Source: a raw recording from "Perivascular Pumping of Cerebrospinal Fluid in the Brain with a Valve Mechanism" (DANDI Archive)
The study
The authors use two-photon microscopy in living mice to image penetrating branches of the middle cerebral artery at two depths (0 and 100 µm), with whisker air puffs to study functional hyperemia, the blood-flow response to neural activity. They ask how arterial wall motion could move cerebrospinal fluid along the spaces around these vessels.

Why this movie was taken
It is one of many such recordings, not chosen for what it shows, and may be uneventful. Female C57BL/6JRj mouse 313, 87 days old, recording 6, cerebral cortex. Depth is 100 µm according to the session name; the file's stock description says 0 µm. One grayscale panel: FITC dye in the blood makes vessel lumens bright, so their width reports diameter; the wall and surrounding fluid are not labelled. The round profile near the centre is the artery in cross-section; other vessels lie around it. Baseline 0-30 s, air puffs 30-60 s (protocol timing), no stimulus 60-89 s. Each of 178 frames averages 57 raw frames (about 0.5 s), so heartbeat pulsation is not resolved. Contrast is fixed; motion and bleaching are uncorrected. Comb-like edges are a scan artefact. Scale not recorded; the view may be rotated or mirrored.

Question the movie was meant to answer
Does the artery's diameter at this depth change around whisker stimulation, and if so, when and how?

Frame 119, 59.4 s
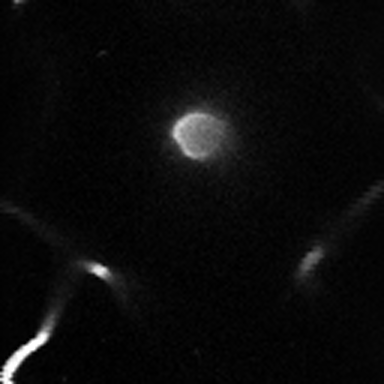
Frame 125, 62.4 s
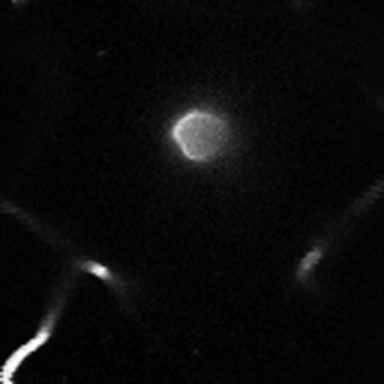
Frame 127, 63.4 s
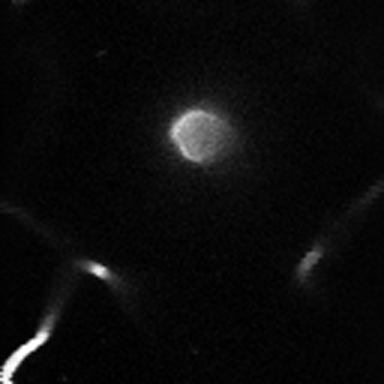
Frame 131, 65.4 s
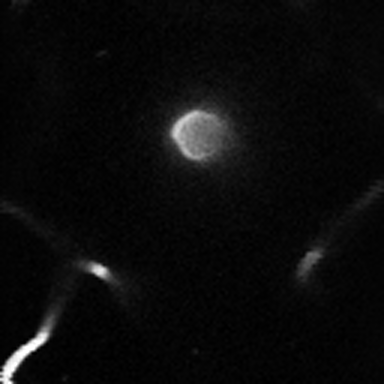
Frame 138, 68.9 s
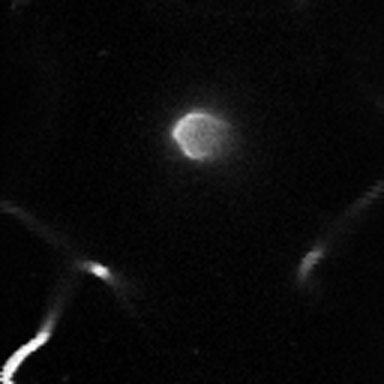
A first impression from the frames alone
The artery re-dilates about 2 s after the puffs end. Seen: the lumen rests about 6% above baseline until 61.4 s, then widens to about 14% at 63-64 s and falls to about 7% by 67.4 s. Established: loss of sensory drive should let tone return. Inference: a neural off-response or arousal at stimulus end could drive it, or it could be the last beat of a rhythm. Its delay resembles the 2-3 s onset delay. The notes say a second deep recording shows it and a surface recording does not, so it may depend on depth or on the trial.

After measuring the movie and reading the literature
Artery's last widening may be another beat
In two of six recordings, both apparently of one mouse brain artery, the artery widened again one to two seconds after whisker puffs nominally stopped, but it had already widened three times during the puffs, so the last widening need not be a reaction to the puffs ending.

The cause of this event was not tested: puff duration was not varied, and no trigger, behaviour or neural signal is available. What can be shown is narrower.

The re-dilation is real. After the puffs the artery sits about 5-6% above resting diameter, starts to widen at 61.8 s, peaks at +13.9% and is near +7% by 67.4 s, against baseline noise of 0.67%. Nearly the whole outline moves outward and two thresholds agree. Tissue displacement is far smaller than the widening; a nearby capillary dims slightly with each dilation, so a small accompanying shift is possible. Half-second averaging could blur the onset but could not create the event.

It is the fourth of four dilations. The artery had already widened from 33, 39 and 51 s. A second deep recording of apparently the same artery (rec_16006609) widens from 33, 42, 51 and 61 s. These two of six movies are the only ones with an onset just after offset. In another mouse (rec_16006593) a late dilation begins before offset, and three movies have no such event. Depth is therefore unsupported: two of four deep movies lack it.

The best reading, at about 60%, is another member of a train already under way. Earlier spacing predicts the next onset at 59.7-60.7 s with a spread of about 2-2.6 s; it came at 61.8 and 61.0 s. The two recordings agree just as closely at 51 s, when no stimulus changed. In 6609 the rise follows offset much faster than the first rise follows onset, as expected if it was triggered before offset; in the main movie that difference is small and depends on the measure.

Several results count against this reading. The train is not demonstrably rhythmic: random beats with a 4-6 s dead time are as regular (P=0.07-0.35). Trains appear in three of six movies, all one mouse. After this beat no other is detected in either deep movie, which a free-running train would not predict. Resampled spacing puts a beat in the post-offset window in both deep movies only 12% of the time. An off-response, or an offset that resets and ends the train, remains possible at about 14%.

Arousal is also open, at about 18%: awake mice given 30 s puffs run at onset and offset (PMC9780254), but whether this mouse was awake is unknown.

Repeated dilation in sustained stimulation is already in print, and a model proposes a post-stimulus dilation (PMC13138759). The source paper could not be opened. Varied puff durations with recorded triggers and running would decide.

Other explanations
(1) Arousal or running at offset (about 18%). For: PMC9780254 reports running at puff onset and offset in awake mice. Against: no movement transient near 60-61 s separate from dilation-linked displacement, though 0.5 s averaging could hide one; that paper says arteriole diameter returned to baseline after the stimulus despite more running. Whether this mouse was awake is unknown. (2) Sensory off-response, or an offset that resets and ends the train (about 14%). For: 2 of 2 deep movies of this artery have it, it is the largest peak in 6609, and no beat was detected afterwards; in the main movie its delay is only about 0.4 s shorter than the onset delay at 15% rise. Against: 4 of 6 movies lack a post-offset onset. (3) Puffs running later than nominal, so the rise began during stimulation (about 5%); not testable from these files. For: a 2.5 s onset delay is long for arterioles (established knowledge). (4) Focus, motion or processing artefact as sole cause (about 3%): opposed by; residual capillary dimming reported above. Averaging 57 raw frames (0.5 s), fixed contrast and 3x enlargement could blur the onset by about 0.5 s and hide brief movement, but could not create a 5 s, 8-point widening; the excerpt omits only the last 54 of 10,200 raw frames. 
Chance: mouse 313 in-stimulus beat rate predicts 0.95 onsets in three 3.5 s post-offset windows, 2 seen, P=0.25; resampled intervals put a beat in that window in both deep movies with P=0.12. Using only the two deep movies (4 onsets in 44 s, 0.64 expected, 2 seen) gives P about 0.13 (hand calculation). All post hoc and underpowered: they neither demand nor exclude an offset effect. DEPTH: unsupported; 2 of 4 deep movies and 0 of 2 surface movies show it, but both positives share one artery. 6612's artery profile cannot be identified as the same vessel.

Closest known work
Nearest: PMC9780254 (opened, passages). Penetrating arterioles, awake mice, 30 s whisker puffs: dilation and smooth-muscle calcium have two phases, running occurs at onset and offset, astrocyte calcium can be locked to onset and offset. Same stimulus and vessel type; differs in that diameter returned to baseline after the stimulus, with no post-offset arteriole peak in the passages read. PMC13138759 (opened): model in which constriction and re-dilation may cycle two to three times in a 30 s stimulus, with vasomotion near 0.1 Hz; it cites anaesthetised-rat work with a positive BOLD signal immediately post-stimulus and suggests dilation by astrocytic potassium. It supplies repeated beats and an idea for a post-stimulus dilation, but is a model. PMC12715225 (opened, passages): 0.1 Hz vasomotion in anaesthetised rat, largely independent of neural activity. PMC9010417 (opened, passages): locomotion raises late haemodynamic signals; no offset peak in passages read. PMC10500159 and PMC3100929 were not available. Left as new: only the trial-level detail that one artery's train included a beat 1-2 s after nominal offset in both deep recordings.

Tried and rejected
Regular 10 s rhythm: not separable from random beats with a 4-6 s dead time, so dropped. Further beat near 72 s: not above noise. Claim that an off-response must be about twice as fast as the onset response: holds in 6609, not robust in the main movie. Depth as cause: fails across movies. Train fixed by puff timing alone: main and 6609 agree partly after 38 s (r=0.48), but 6612 from the same mouse disagrees (r about -0.4). Background noise as a hidden puff trigger: brief bursts at unrelated times. Masked registration as a movement proxy: follows dilation without lag, no separate offset transient.

